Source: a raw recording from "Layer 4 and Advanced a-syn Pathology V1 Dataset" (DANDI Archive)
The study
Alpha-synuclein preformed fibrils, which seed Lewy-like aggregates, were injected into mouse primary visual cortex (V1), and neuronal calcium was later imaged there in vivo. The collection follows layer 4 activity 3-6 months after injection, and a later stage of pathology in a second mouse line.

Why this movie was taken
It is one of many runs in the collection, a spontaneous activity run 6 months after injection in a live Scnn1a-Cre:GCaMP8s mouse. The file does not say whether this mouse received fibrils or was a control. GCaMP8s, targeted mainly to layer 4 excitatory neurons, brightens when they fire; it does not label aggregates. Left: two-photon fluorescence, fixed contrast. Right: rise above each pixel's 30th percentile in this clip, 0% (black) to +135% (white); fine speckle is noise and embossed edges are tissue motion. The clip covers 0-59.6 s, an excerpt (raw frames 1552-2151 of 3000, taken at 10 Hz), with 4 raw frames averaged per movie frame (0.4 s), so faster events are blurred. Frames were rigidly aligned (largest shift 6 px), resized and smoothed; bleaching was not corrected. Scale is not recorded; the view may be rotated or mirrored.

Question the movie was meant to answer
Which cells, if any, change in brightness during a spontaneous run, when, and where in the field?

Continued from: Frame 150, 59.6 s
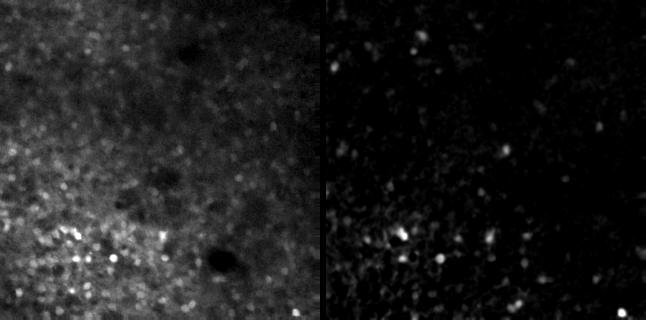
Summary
Layer 4 excitatory neurons receive thalamic and recurrent cortical input. When they spike, calcium entry brightens GCaMP8s. Over this minute of V1 activity without a visual stimulus, firing passed among scattered neurons, mostly on individual schedules, but some changes were shared. A few cells were active at 0 s. Larger sets built up from about 12 to 18 s and again from 23 to 33 s, widest near 30 s with roughly 30-35 clear somata. One border neuron led both, and about half the 29-32 s set had been active at 16-17 s. Both sets faded almost together, at 18.0-19.2 s and 33.2-34.4 s, as the whole field dimmed; a deeper dip came at 22.4-22.8 s. After 34 s different cells took over: a patch neuron stayed high from about 36 to 45 s, patch neighbours rose almost together at 38.4-39.2 s and 43.2 s, and one patch cell re-fired alone at 48.4 s and stayed at the display maximum through 52.8 s. Near neighbours exchanged the strongest activity by 57.6-59.6 s.

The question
The movie answers the question partly. Many individual somata clearly change, in the patch, along its border, around the vessel gap and in the dimmer tissue. Activity is sparse at 10.0 s, 19.2-20.0 s, 22.8 s, 34.4-38.4 s and 41.2-41.6 s, and widest near 30 s. The best-supported cells also brighten in raw fluorescence, including the patch leader at 36-45 s and the burst at 48.4-52.8 s. Weak patch rises and haze are uncertain because of tissue motion. The field-wide falls have two readings, network quieting or a focus shift: another mouse's steadier recording has dips as large, so movement is not required, but here the pattern of quiet tissue also changes around 34 s. Spike timing within 0.4 s, exact cell counts and any effect of synuclein cannot be read from this clip.

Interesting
1. Overlapping sets were active at 12-18 s and 23-33 s, then gave way to different neurons; none of the 29-32 s set was among the 17 or so most sustained cells at 47-52 s. This could be a recurring assembly released when shared drive ends, or a change in imaging depth. I am fairly sure of the turnover, not of its cause. A structural second colour to track depth, with pupil and running recorded, would separate them.

2. Patch neighbours sometimes rise together, then diverge (38.4-40.4 s, 43.2-46.8 s), as if shared input recruits them but does not set their later firing. My confidence is moderate, since movement overlaps the first episode. Motion-corrected, neuropil-subtracted correlations against distance and time-shuffled traces, then thalamic silencing, could test it.

3. Some patch somata look bright in raw fluorescence throughout yet show little rise. They could express more sensor, hold high resting calcium or fire so steadily that the percentile baseline hides it. The contrast is fairly secure, but its meaning is a guess. Fluorescence-lifetime calcium imaging with a suitable indicator, longer recordings and later phospho-synuclein staining of the same cells could separate these.

